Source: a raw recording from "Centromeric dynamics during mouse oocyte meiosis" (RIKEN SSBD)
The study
Confocal time-lapses of mouse oocytes in meiosis, covering SUMO, PIAS ligases, Sgo2 and PP2A at centromeres, and centromeric cohesion.

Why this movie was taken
It is one of several recordings of a two-tag kinetochore fusion, made with a Rec8 fragment that is, by its name, either cleavable or non-cleavable; presumably the two are to be compared. This oocyte expresses the non-cleavable version, mEGFP-Rec8f(nc)-mCherry-CENP-C. Left panel: fluorescence, mEGFP green and mCherry magenta, so overlap looks white; both tags are probably on this fusion, but the archive's colour key is unreliable. By its layout, the fusion probably reports whether the tags stay joined (our inference). Right panel: transmitted light, middle plane. 270 frames, about 2.01 min apart, 0 to 539.9 min; 0.138 µm per pixel, field 35 µm. The meiotic stage at the start is not recorded, and no treatment is mentioned. Fluorescence is a maximum projection of only 5 planes 3.9 µm apart, so spots between planes may be missed and depth is lost. Images are smoothed, with fixed contrast; bleaching is uncorrected. 28 frames are missing and black. Whole-field jumps are probably microscope re-centring.

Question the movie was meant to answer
How do the green and magenta signals at kinetochores behave, relative to each other and to the chromosomes' movements, as meiosis proceeds with this fusion?

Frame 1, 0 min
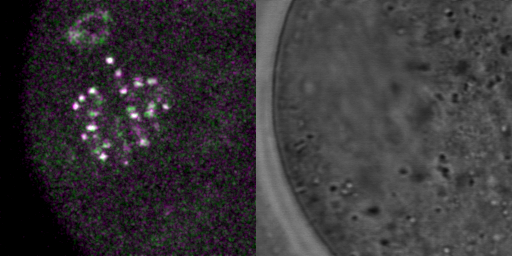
This is a mouse oocyte in meiosis, with its chromosomes marked at their kinetochores, the protein assemblies that bind spindle microtubules. In meiosis I, mouse oocytes pair 20 chromosome sets as bivalents, held together by cohesin containing Rec8. At anaphase I separase cuts Rec8 along the arms, while Sgo2 and PP2A protect it at centromeres, so sisters stay joined until meiosis II. Here CENP-C probably anchors the fusion at kinetochores: cutting the Rec8 fragment would free mEGFP and leave mCherry behind. This non-cleavable version should keep both, making it a control for separase activity and for losses such as bleaching.

Both tags coincide at most of the roughly 30 detectable kinetochores, as expected if the fusion is intact, although their ratio varies between spots in this noisy image. The kinetochores spread over about 15 by 11 µm, and no nuclear envelope is visible, so the oocyte is in late prometaphase or metaphase I. Lack of a single row does not exclude metaphase, because each stretched bivalent carries its two kinetochore pairs several micrometres apart and only five planes are imaged. The chromosomes lie beneath the cortex in smooth, granule-poor cytoplasm, probably the spindle region. A ring of weaker signal, about 6 µm across and roughly 12 µm from the group's centre, is probably fusion protein at one spindle pole; similar patches flank the chromosomes at this stage in other oocytes expressing these fusions.

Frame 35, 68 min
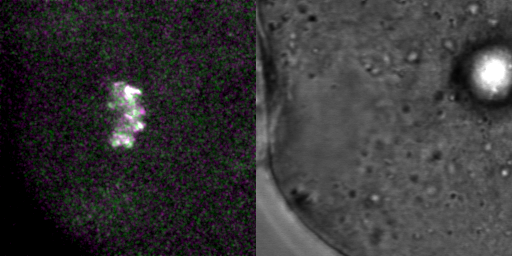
The oocyte goes through anaphase I: homologous chromosomes part and move to opposite spindle poles. At 12 min the kinetochores begin to stretch along the spindle axis, and by 14 min they are two separate sets with their centres about 15 µm apart, widening to 20 µm at 16 min and at least 23 µm at 18 min. One set travels toward the weak ring seen at the start, which supports its being a spindle pole. The cortex indents between the sets at 16 to 18 min, as polar body cytokinesis begins.

By 26 min one set fills the view, and by 30 min it has packed into a dense band about 9 by 4 µm, which persists. Smooth, granule-poor cytoplasm tapers from it toward a folded, dark cortex, like the remains of the spindle midzone. The later tilt of band and folds together suggests the whole egg is turning.

This is the decisive interval for the fusion. In other mouse oocytes, separase sensors are cut only in the last half hour before polar body extrusion (PMC12017502). In two oocytes of this dataset with the cleavable fusion, mEGFP at kinetochores falls to about 60 to 70% of its value relative to mCherry within 20 to 35 min of anaphase onset. Here the ratio stays within roughly 5 to 10% of its starting value through 68 min, so the non-cleavable fragment very probably resisted separase.

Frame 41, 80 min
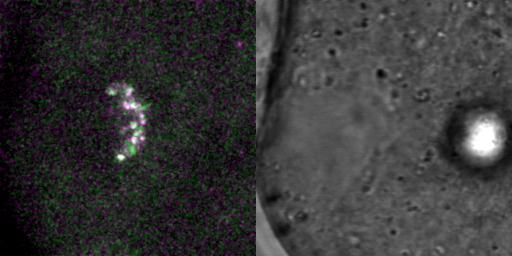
The chromosome set kept in the egg is loosening from its compact telophase mass, as expected when an egg passes straight into meiosis II without rebuilding a nucleus. The kinetochores stay crowded until about 74 min, then open into a thin arc about 11 µm long, resolving into separate spots by 78 to 80 min. Shifting attachments, as the old midzone gives way to a meiosis II spindle, probably drive this.

The arc bows into the egg along the inner edge of the smooth, granule-poor cytoplasm, leaving most of that zone between chromosomes and cortex. That is where the midzone of the first division would lie, since the partner set left toward the cortex.

Both tags persist at most kinetochores, with no loss of mEGFP relative to mCherry. The spots favouring one tag change between frames, so sparse planes, noise or movement between exposures explain them better than Rec8 cleavage; the dimmer arc probably reflects less overlap.

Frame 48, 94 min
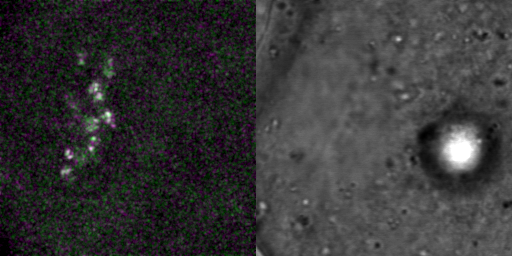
The kinetochores are spreading apart, as microtubules probably pull and sort individual chromosomes on a growing meiosis II spindle. Spots appear on the cortex-facing side of the arc by 82 to 84 min, opening it into a looser band. The band then lengthens from about 11 to 16 µm by 94 min while staying about 5 µm wide, and lies within the smooth, granule-poor cytoplasm.

Because homologues separated earlier, this is prometaphase II: each chromosome now carries two sister kinetochores that must exchange their shared attachment to one pole for attachments to opposite poles. A new spindle forming around a compact set would first have to loosen and spread it, as seen here, before congression can begin.

Both tags persist at most kinetochores, and spots favouring one tag change between frames. Averaged over the group, mEGFP does not fall relative to mCherry and if anything is slightly raised, the opposite of cleavage. The dimming of both tags probably reflects dispersal and sparse planes, perhaps with bleaching.

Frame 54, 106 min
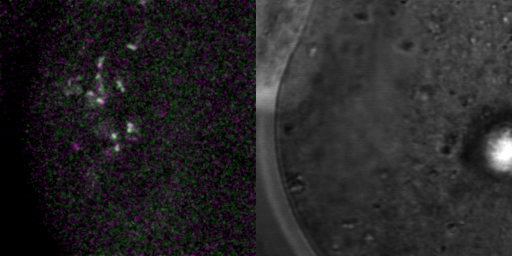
The kinetochores keep dispersing: chromosomes probably slide apart on an expanding meiosis II microtubule array rather than gathering into a plate. The band, about 5 µm wide at 94 min, becomes a loose field roughly 9 by 20 µm, most of that by 100 min, with gaps between small groups and no clear mid-line by 106 min. Around 100 min many resolve into doublets about 1 µm apart, probably the sister kinetochores of individual chromosomes, still held together by centromeric cohesion.

The egg's edge, now in view, borders a textured body outside the membrane, which is probably the first polar body formed after the earlier division.

Both tags remain together at most kinetochores. One faint mCherry-dominated spot at 106 min, in a dimmer frame, is not evidence of cleavage.

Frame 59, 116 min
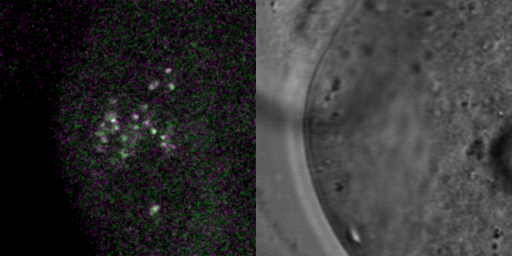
The egg's chromosomes are probably starting to sort along a meiosis II spindle axis, with most gathering while a few lag near what may be its ends. The kinetochores form a long, irregular band roughly parallel to the cortex at 108 min and are widely scattered over about 23 µm by 112 min. From 114 min most occupy a group about 10 µm across, which by 116 min is slightly broader toward the cell interior than along the cortex. A few kinetochores stay about 10 to 12 µm from its centre on opposite sides, as uncongressed chromosomes near spindle poles would.

Faint streaks in the granule-poor zone run roughly along the cortex and could be spindle fibres on this axis. Early congression in prometaphase II therefore seems likely, but no plate has formed.

The dimness at 106 min was temporary: spots brighten again by 108 min. Both tags remain at most kinetochores, and the colour bias of individual spots keeps shifting, giving no evidence of separation.

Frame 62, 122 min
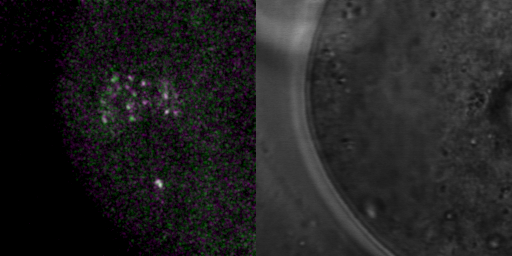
Chromosomes are congressing on the egg's meiosis II spindle. Lagging kinetochores on one side, nearly 10 µm from the main group's centre at 116 min, approach by 118 min and have joined it by 120 to 122 min. The group now forms a loose band about 10 by 6 µm, reaching inward from near the cortex, as a plate would across a spindle lying along the cortex. One kinetochore pair still lies about 12 µm away on the other side, probably near a pole.

The textured body outside the egg is very probably the first polar body. It contains weak cytoplasmic signal, and at 118 and 120 min it shows kinetochore spots carrying both tags, so the chromosomes sent there at anaphase I have also kept, or regained, an intact fusion.

That overlap is weaker evidence than the steady ratio during the division itself. In an oocyte of this dataset with the cleavable fusion, mEGFP returns to kinetochores about an hour after anaphase I, probably as new fusion protein loads once separase is off again, so by now both versions would look alike.

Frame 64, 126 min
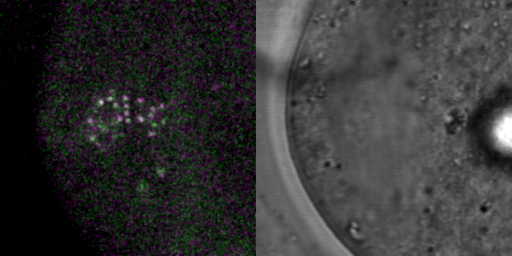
The main chromosome group is holding its place on the probable meiosis II spindle, while the outlying chromosome seems to be joining it slowly. Its kinetochores lie about 12 µm from the group's centre at 122 min, about 10.5 µm at 124 min and 9 to 10 µm at 126 min. Microtubule motors or lengthening kinetochore fibres probably drive this, though movement in depth could account for part of it. By 126 min the outlier is dimmer, and a second faint signal sits about 3 µm from it. This could be a separated sister or another chromosome entering an imaged plane, so I do not read it as loss of cohesion.

The group stays about 10 by 7 µm. It is better resolved by 126 min, with more than 20 kinetochores in two loose clusters, but it has not narrowed into a plate, as if attachments are still being corrected.

Both tags remain at most kinetochores. The outlier's colour bias changes with each frame, which is noise or movement rather than cleavage.

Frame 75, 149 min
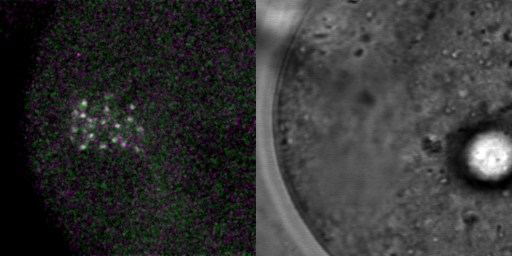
The egg's chromosomes are completing congression on the probable meiosis II spindle: they sway along its axis, then gather into one group. At 130 min the kinetochores form an open arc about 13 µm long parallel to the cortex, with the outlier at one end. By 134 min it can no longer be told apart from an inner cluster, so the outlier has probably joined. A straggler then appears on the opposite side at 140 min, about 7 µm from the centre, and is gone by 145 min, leaving a compact oblique band. Attachments were probably being exchanged and corrected from both poles.

By 149 min about 25 kinetochores fill a group roughly 10 by 7 µm. This is still wide for a metaphase II plate, so alignment is incomplete or the plate is tilted in this projection.

Both tags remain at most kinetochores. The isolated mCherry-only speck at 149 min is probably noise, and nothing indicates cleavage.

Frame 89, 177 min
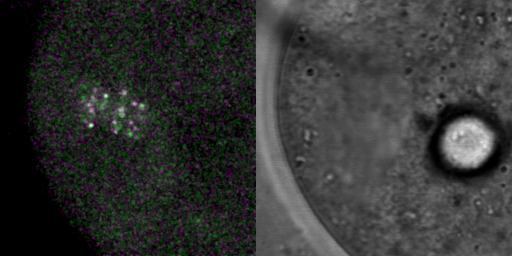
The egg's chromosomes have reached a near-steady arrangement on the probable meiosis II spindle. Through 177 min no straggler returns near the poles, and the kinetochore group keeps a span of about 9 to 10 µm while its shape fluctuates. It opens into a loose ring with a sparse centre at 153 min, is nearly round at 167 min, and is a shorter oblique band by 177 min. This supports a tilted plate seen partly face-on over incomplete alignment, though slow congression is not excluded. Gaps between two clusters at 167 and 177 min are not anaphase, because the total span does not grow.

Mouse eggs normally hold at metaphase II until fertilisation, so this stability may be the start of that arrest. Both tags remain at most kinetochores, with shifting biases but no consistent loss of mEGFP; however, with separase normally kept inhibited here, this is no new test of cleavage.

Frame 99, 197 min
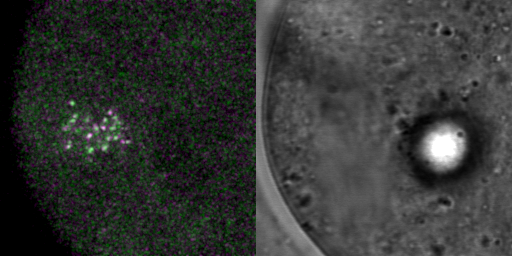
The egg's chromosomes are still holding together, consistent with metaphase II arrest, where cytostatic factor normally keeps the anaphase-promoting complex inactive and separase restrained. The kinetochore group stays about 9 µm long, while its shorter side goes from about 7 µm to 9 µm at 187 min, when the centre looks sparse, and back to 7 µm by 197 min. A disc-like plate rocking relative to the view would do this, although small chromosome oscillations could contribute. The edge kinetochores at 187 and 197 min lie only about 5 µm from the centre, so they are not clear polar stragglers.

The large refractile sphere in the cytoplasm, perhaps an oil droplet left by microinjection, appears smaller and brighter mainly because focus changes, suggesting the egg is shifting in depth or turning.

Both tags remain at most kinetochores. By 193 to 197 min several favour mEGFP, opposite to what cleavage would produce; noise or mCherry bleaching could explain it.

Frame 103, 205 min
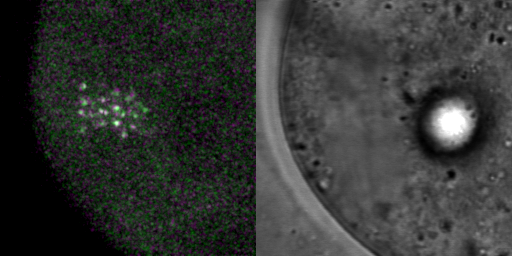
The egg's chromosomes are still held together on the probable metaphase II spindle, with no sign of anaphase. The kinetochore group stays about 9 µm long, and its shorter side remains at about 6 to 7 µm through 205 min. The group also keeps roughly the same distance from the cortex, so the shift between frames is movement of the whole egg or the field rather than spindle migration. Individual kinetochores change their arrangement within this steady outline, but they cannot be followed reliably, so small oscillations and changes in tilt or depth remain possible.

Both tags remain at most kinetochores. Some spots lean toward mCherry at 199 to 201 min, but averaged over the group the mEGFP bias noted at 193 to 197 min continues through 205 min, at roughly 20 to 35%. Single-frame averages scatter by about half as much, so the trend is not yet firm; mCherry bleaching could explain it, whereas cleavage would shift the ratio the other way. With separase probably still inhibited, the overlap fits an intact fusion but does not test its resistance.

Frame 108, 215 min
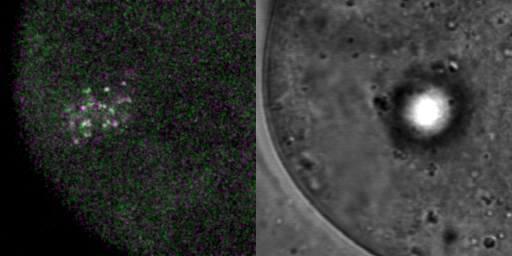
The egg's chromosomes remain held together, as the probable metaphase II arrest predicts, but their arrangement on the spindle is not fixed. The kinetochore group keeps a span of about 8 to 10 µm and roughly the same distance from the cortex, while its slant reverses between 205 and 215 min. Its shorter side stays at about 6 to 7 µm meanwhile, so the plate neither opens out nor thins; small turns of the egg, chromosome oscillations or different kinetochores entering the sparse planes could all produce the reversal.

At 213 min the kinetochores fall into two clusters separated by a narrow gap. This is not anaphase: the total span is no longer than before, about 8 µm, and the gap has partly filled by 215 min. The smooth, granule-poor zone persists around the group, consistent with a retained spindle.

Both tags remain at most kinetochores. The mCherry lean at some spots at 207 and 215 min is weaker in the frames between, so it does not indicate cleavage.

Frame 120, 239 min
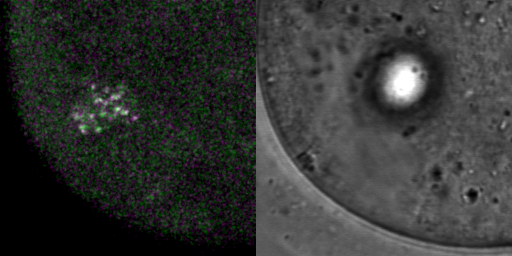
The egg's chromosomes remain aligned on the probable metaphase II spindle. The kinetochores fill a group about 8 to 9 by 6 to 7 µm at 219 to 223 min. At 227 min they lie briefly in a band only 4 to 5 µm wide, but the width returns to about 6 µm or more by 235 to 239 min, so the narrowing does not last. More lasting is the slant: from 227 min the long side mostly points obliquely from the cortex toward the cell interior, while the smooth, granule-poor zone extends along the cortex on both sides, as expected for a plate crossing a spindle parallel to the surface. In other mouse eggs the metaphase II spindle is actively kept close and parallel to the cortex (PMC8448345).

No second group moves away and the band does not lengthen, so there is no sign of anaphase II. Both tags stay together at most kinetochores. The group leans toward mEGFP at 239 min but toward mCherry at 221 and 229 min, so this remains fluctuation rather than cleavage.

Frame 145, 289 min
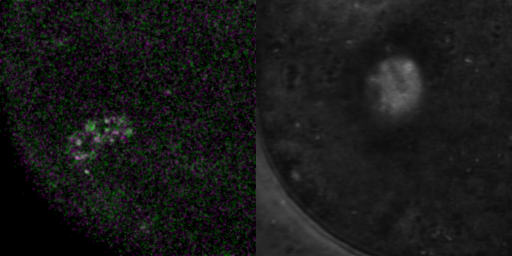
The egg's chromosomes remain on a metaphase II spindle, as expected if separase is still restrained and anaphase II has not begun. The kinetochore band stays about 8 to 9 µm long while its width fluctuates from frame to frame, from 5 to 5.5 µm at 273 and 289 min to about 7 µm at 255 and 281 min. This fits small changes in tilt or chromosome position, with no second set separating.

Faint streaks lie about 14 µm from the band on opposite sides, on a line nearly perpendicular to it. They are close to noise in single frames such as 281 to 289 min, but they recur at the same places relative to the chromosomes through this whole interval. They are therefore probably weak fusion protein at the two spindle poles, marking a spindle about 28 µm long crossed by this plate. One spot at 289 min lies just outside the cortical end of the band; it may be a briefly displaced chromosome.

Both tags persist at most kinetochores, with variable bias and no consistent mEGFP loss. The signal is dimmer at 289 min, but transmitted light falls too, so this is probably optical.

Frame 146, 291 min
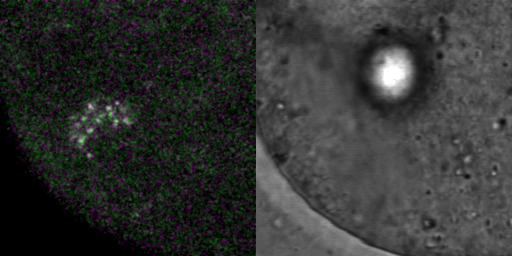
The egg's chromosomes remain in one group on the probable metaphase II spindle, with no sign of anaphase II. The kinetochores still span about 8 to 9 µm and now form a slightly bowed band. The group moves about 2 µm, but the cortex and the refractile sphere move by a similar amount, so the egg or field shifted rather than the spindle. The kinetochore just outside the cortical end of the band moves with it and stays about 2 µm away. It is therefore probably real, either a slightly displaced chromosome or the edge of a tilted plate.

The faint patches flanking the band also seem to move with it, which modestly supports spindle poles, though they remain near noise. The smooth, granule-poor zone around the band is visible again, consistent with a retained spindle.

Both tags coincide at most kinetochores. Spots sharpen as transmitted light recovers, so the dimness at 289 min was optical and not loss of fusion protein.

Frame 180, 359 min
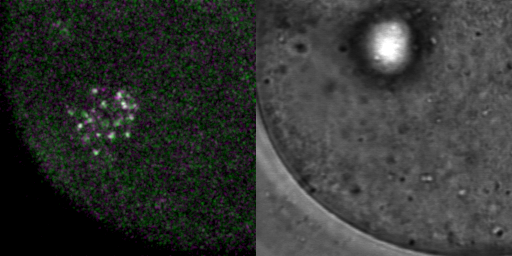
The egg's chromosomes stay on the metaphase II spindle without entering anaphase II, while their plate flickers in width. The kinetochore group is about 8 to 9 µm long, and its shorter side varies between about 5 and 8 µm from frame to frame: it is broad at 303 and 325 min as well as at 359 min, when the group opens to about 8 µm on both sides with a sparse centre. This is recurrent variation rather than a single loosening. No second set moves away, so sister separation remains undetected, as expected if separase is still inhibited.

The patches at the probable spindle poles persist throughout, and the one nearer the cortex is now clear, about 14 to 15 µm from the group. That distance barely shortens by 359 min, so a large turn of the spindle is unlikely. A modest tilt of about 20 to 25 degrees would nevertheless shorten it by less than a tenth while adding several micrometres to the apparent width of a disc-like plate. Tilt and chromosome oscillation along the axis therefore both remain possible.

Both tags persist at most kinetochores. The group leans toward mCherry at 325 min but slightly toward mEGFP by 359 min, so cleavage is not indicated.

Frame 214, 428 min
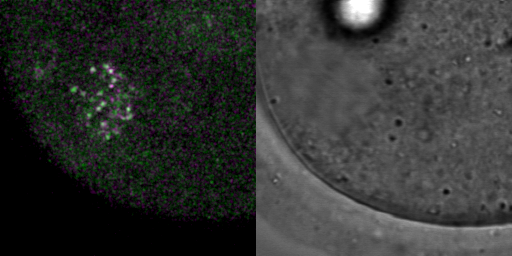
The egg's chromosomes remain together on the metaphase II spindle, with no anaphase II after more than seven hours of recording. The kinetochore group continues to vary in width, about 9 by 6 to 7 µm at 379 to 405 min apart from broader moments such as 393 min. From about 410 min it stays broader, reaching about 9.5 by 8 µm by 428 min.

The spindle poles favour tilt as part of the cause. The two patches are about 25 to 26 µm apart from 381 to 399 min. By 428 min the one nearer the cortex lies only about 9 to 10 µm from the group, and its partner is no longer clear. A spindle tipping in depth would foreshorten this distance, move the partner out of the imaged planes and broaden the plate; spindle shortening or chromosome oscillation is not excluded. The line through the group and remaining patch also swings toward the cortex, through egg turning or spindle rotation.

Both tags persist at most kinetochores. Individual spots lean either way at 428 min, without the general mEGFP loss that cleavage predicts.

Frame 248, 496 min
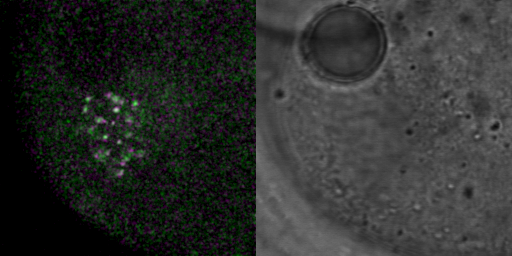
The egg's chromosomes still show no anaphase II, and their plate now looks broader than at any time since congression. The kinetochores stay in a group about 7 to 8 by 10 µm throughout, slightly longer as well as wider than before, with a ring-like outline and sparser middle at 462 min. No second set moves away.

The probable cortical pole remains about 9 to 10 µm from the group until 484 min, often as a streak parallel to the cortex, as a broad pole on a barrel-shaped meiotic spindle might appear. Its persistently short distance favours a tipped spindle, with the plate seen more face-on. Tilt alone should not lengthen the plate, however, so a shorter spindle with looser alignment also fits. Diffuse signal on the inward side could mark the other half-spindle. The patch is not clear at 496 min, when a change of focus could hide it.

Both tags remain at most kinetochores. Single frames vary, but on average the group now leans toward mEGFP by roughly 15 to 25% compared with the start. This is the opposite of cleavage and could reflect slow mCherry bleaching or the display scaling of dimmer spots.

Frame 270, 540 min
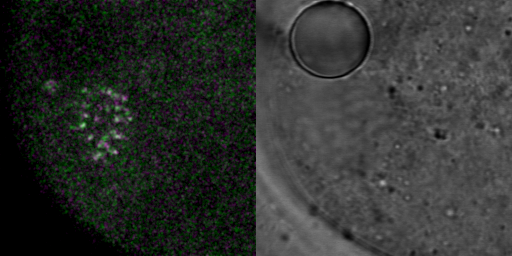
The egg's chromosomes end the recording still on a metaphase II spindle, with no anaphase II. Their kinetochores remain in a broad group about 7 to 8 by 10 µm, often with a sparse middle, and no second set moves away.

A patch on the cortex-facing side, about 8 to 10 µm from the group's centre, is faint at 504 min, clearer at 510 min, hard to find by 532 min, then compact and bright at 540 min. Its recurrence on the same side favours the spindle pole, but this compact form with both tags also fits a displaced chromosome or accumulated fusion protein. Spots 7 to 8 µm out at 518 min may be briefly displaced chromosomes, although focus shifts then, so depth could explain their coming and going.

Both tags persist at most kinetochores, as expected if non-cleavable Rec8 keeps them joined, with the slight lean toward mEGFP continuing. Resistance to separase rests on the steady ratio through anaphase I, when cleavable fusions in this dataset lose mEGFP; the long arrest adds stability but no further test.

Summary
In meiosis, cohesin containing Rec8 holds chromosomes together until separase cuts it, while CENP-C probably anchors this fusion at kinetochores. The recording starts in late meiosis I, with kinetochores spread over about 15 µm. Anaphase I follows at 12 to 18 min: the kinetochores split into two sets whose centres move from about 8 to at least 23 µm apart, and the cortex indents between them. The set kept in the egg packs into a dense band by 30 min, and a polar body with kinetochore spots is seen at 118 to 120 min.

The egg's kinetochores loosened from about 78 min and scattered over about 23 µm by 112 min. They then regrouped, probably as a meiosis II spindle sorted the chromosomes, and the outliers had joined by about 145 min. The group stayed together to 540 min, about 8 to 9 by 5 to 8 µm with frame-to-frame variation, and persistently broader, about 10 by 8 µm, after about 410 min. No second set moved away, as expected of metaphase II arrest, when separase is normally restrained (PMC9656630). Spindle and stage were inferred without a tubulin or DNA label.

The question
The mEGFP and mCherry signals coincide at most detectable kinetochores throughout, whether these are scattered (0 and 116 min) or grouped (197, 289 and 540 min). The decisive interval is anaphase I and the hour after it, when the ratio of mEGFP to mCherry stays within roughly 5 to 10% of its starting value. In two oocytes of the same dataset with the cleavable fusion, mEGFP falls to about 60 to 70% relative to mCherry within 20 to 35 min of anaphase I, and in one of them it is seen to recover about an hour after division. Two more non-cleavable oocytes show no such dip. The non-cleavable fragment therefore very probably resists separase, and the tags stay joined as chromosomes separate, compact, disperse and congress.

The later overlap, including that in the polar body, does not test cleavage, because cleavable fusions have also regained mEGFP by then and no anaphase II occurred. Over the whole recording the ratio drifts toward mEGFP by roughly 15 to 25%, the opposite of cleavage, perhaps through mCherry bleaching. The ratios come from smoothed, contrast-scaled images, with some saturated pixels and few oocytes, so they are approximate.

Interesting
1. The kinetochore plate becomes lastingly broader after about 410 min, as the visible spindle-pole patch shortens from about 14 to 9 µm from the chromosomes. Both changes are clear; their cause is not. Spindle tilt is likely, but a shorter spindle with weakening alignment is possible. Dense z-stacks with tubulin and DNA labels, alongside uninjected eggs, would separate these.

2. Weak fusion signal collects at probable spindle poles. The 0 min ring lies about 12 µm from the kinetochores' centre, and one chromosome set moves toward it at anaphase I. In metaphase II, opposed patches stay about 14 µm from the plate from about 215 to 350 min, and other oocytes show similar patches in meiosis I. Confidence is fairly high for the position, low for what binds there. Pericentrin and DNA staining would tell.

3. After anaphase I, chromosomes scatter widely before congressing (94 to 112 min). The scattering and its place in prometaphase II are clear. It could be normal spindle assembly or an effect of tethering the fusion at kinetochores. Tracking chromosomes in eggs with H2B alone and with the cleavable fusion would test this.

